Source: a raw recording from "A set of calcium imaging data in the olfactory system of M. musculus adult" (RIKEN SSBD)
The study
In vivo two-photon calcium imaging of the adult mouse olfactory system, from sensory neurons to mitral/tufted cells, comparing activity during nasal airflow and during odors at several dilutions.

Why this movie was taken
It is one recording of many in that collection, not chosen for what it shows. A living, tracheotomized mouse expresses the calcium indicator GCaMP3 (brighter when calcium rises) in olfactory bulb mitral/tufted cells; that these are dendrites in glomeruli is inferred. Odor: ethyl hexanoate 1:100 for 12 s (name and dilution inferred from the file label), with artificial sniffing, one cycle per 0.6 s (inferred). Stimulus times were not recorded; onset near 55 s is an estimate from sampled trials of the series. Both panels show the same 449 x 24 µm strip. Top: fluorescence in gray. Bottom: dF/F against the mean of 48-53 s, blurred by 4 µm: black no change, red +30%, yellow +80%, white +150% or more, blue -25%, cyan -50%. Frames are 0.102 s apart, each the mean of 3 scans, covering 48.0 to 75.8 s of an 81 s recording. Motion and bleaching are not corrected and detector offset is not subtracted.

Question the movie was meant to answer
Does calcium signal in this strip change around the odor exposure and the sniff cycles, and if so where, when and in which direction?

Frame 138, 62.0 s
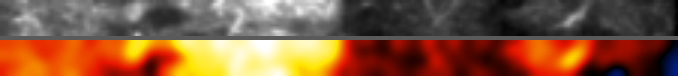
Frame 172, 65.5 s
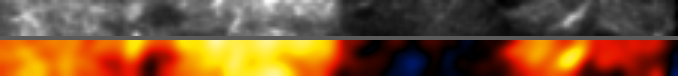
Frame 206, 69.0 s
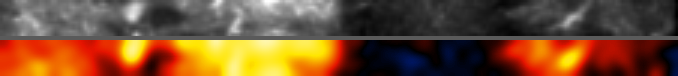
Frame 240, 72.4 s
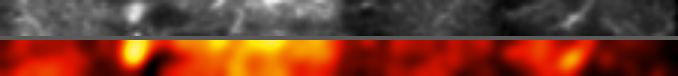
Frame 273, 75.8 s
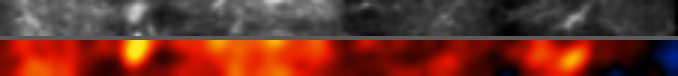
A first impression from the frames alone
The adapted glomerulus revives with large sniff-locked pulses about 5 s after the probable odor end. Tufts peak near 200%, sit at baseline from 65.5 to about 70 s, then from about 72 s pulse with each sniff between about 14% and 35%, a larger swing than at rest. The neighbouring mid-strip territory keeps falling across a sharp border, so shared drift or bleaching is unlikely. Receptor adaptation may recover while residual odor still arrives, making the odor visible again as concentration falls. Rebound excitability or unmasked airflow drive are alternatives (inference). The pulses keep their odor-period phase rather than the resting phase, which slightly favours residual odor. The notes report the same return in three other trials.

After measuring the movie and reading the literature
An odor-silenced glomerulus revives after odor ends
In one patch of a mouse's smell center, the spot that answers a strong fruity odor first fades while the odor is probably still on, then about four to five seconds after its probable end pulses strongly with every sniff again, at the odor's timing rather than that of plain air, in all four repeats of one experiment; the cause was not tested.

What could not be tested comes first. Odor clearance, valve times and receptor input were not recorded, and blanks, other dilutions and other durations are unavailable. The claim covers one territory in one field, seen in 4 of 4 trials; its cause is inferred.

The territory just past mid-strip (C) rises with or before its neighbours at about 55 s, clips the colour scale, and fades to near baseline while the odor is probably still on. The probable odor end is visible: near 67 s, 12 s after onset, neighbours' sniff modulation changes abruptly.

The return is real in 4 of 4. From -6 to +4% at 68.7-70.2 s, C climbs to 20-32% by 73.5-75.5 s, against 2-3% rest variability. Pulses are 1.7-2.3 times rest size. The rise is a ramp with variable steps, not one sharp jump. Drift is small, C is not clipped, and B's pulses are too small to spill this much. Three-scan averaging and the fixed reference could blunt or rescale it, not create it.

Timing is informative. Return phase matches odor phase within 0.03 cycle, intervals including zero in 4 of 4, and differs from rest by 0.41-0.45 cycle in 4 of 4. This makes ordinary airflow drive unlikely. But C is not silent in the gap: it keeps rest-sized, odor-timed pulses, so phase alone does not prove renewed odor drive. Neighbours are mixed: D goes back to rest timing in 4 of 4, A in 2 of 4 with overshoot in 2, while B and E stay shifted.

The best inference is over-driven sensory neurons that recover while weakening residual odor still arrives. In the nearest paper opened, glutamate input is sniff-locked at low concentration and strongly adapting at higher concentration, most in sensitive glomeruli. Sensory neurons fire few onset spikes at high concentration, and input recovers substantially with a 6 s delay. B's brief rise after 67 s fits.

Evidence the other way is substantial. B falls 22-35 points as C rises, sometimes within the same sniffs, which also fits release from inhibition. Crossing times span only 0.2 s, which suits an apparatus event about 5 s after odor end. Published OFF activity is mostly inverted relative to ON, unlike C.

The record has no paper text, and the probable source was not found. What remains new is the delayed return at odor phase, a plausible extension of known adaptation. Blanks, weaker dilutions, varied durations and a photoionization trace would decide.

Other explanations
1. Release from bulb inhibition, or a bulb after-response, about 23%. For: delayed, glomerulus-specific; B drops as C rises; post-odor activity is documented in mouse glomeruli (PMC13066794). Against: published OFF activity is mostly inverted relative to ON, whereas C was a strong ON responder; B's equally large drops at other times bring no C step.
2. Airflow drive unmasked as adaptation wanes, about 10%. For: all regions pulse at rest with a common phase. Against: C is 0.41-0.45 cycle from its rest timing with intervals excluding 0 in 4 of 4. A lasting change in the circuit's airflow phase, which B and E also hint at, is not excluded.
3. Apparatus event about 5 s after odor end, about 14%. For: near-equal crossing times, about 17 s after onset, and B drops nearby. Against: ramp begins earlier, largest step time varies 72.2-73.75 s, D shows no step. No valve record exists to decide.
4. Motion, focus, bleaching, spill or display, about 3%. Against: opposite sign to B, small shifts, no clipping, C's fractional pulse about twice B's.
Could processing of the raw data make it? Each frame averages 3 scans, giving about 5.9 frames per sniff: this blunts pulses and limits timing to about 0.1 s but cannot create a 20-point return in one territory. A fixed reference (48-53 s) and undeducted offset rescale size, not timing or return/rest ratio. Strip projection here averages rows only. The excerpt ends at 75.8 s, so duration is unknown.

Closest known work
Nearest opened: PMC8059884. Same: artificial sniffing, sniff-locked input at low concentration, strong adaptation at high concentration in sensitive glomeruli. Differs: glutamate signal, 4 s odor. Left as new: the delayed, glomerulus-specific return after odor, at odor phase.
PMC8369031, opened: review; few onset spikes at high concentration, predicting transient responses in sensitive glomeruli. No post-odor return in passages read.
PMC13066794, opened: lasting post-odor mitral/tufted activity in mouse glomeruli; but OFF is anticorrelated with ON, and no sniff timing in passages read.
PMC8474650, opened: mitral/tufted adaptation; cites substantial recovery of input with a 6 s delay.
PMC4585128, opened: peripheral habituation lasting minutes after 30 s odor.
PMC7198493, opened: depolarization silencing then recovery over seconds in OMP-mutant neurons.
PMC6397952, opened: concentration-change cells, mostly firing less for decreases.
PMC5719977, opened: no relevant passage. PMC13116878, opened: airflow-driven activity.
PMC6666444 (Lecoq 2009), not in the collection; known through citations only.

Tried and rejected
Gray panel for amplitude: rejected, since the subtracted black level and gamma inflate dF/F; kept for clipping, maps and drift. Spill from B, motion, drift and clipping: insufficient. Negative control: rest windows change by at most 4.2 points in C; the same test detects B's known fall. Common step near 72.25 s: absent in A and D beyond about rest variation, E within it, but present in B; C's own step there is weak in trial 6 (5.8 against 6.9 at rest) and marginal in trial 8 (9.5 against 8.8). This removed my earlier claim of a sharp jump in every trial, and the claim that A always returns to rest timing. The bootstrap interval for A's odor phase in trial 6 wraps and is not used. A bright blob at 122-145 px varies at trial-variable times and is a different event. Fixed odor timing prevents separating trial start from odor end. First drift script failed, repeated in a check.

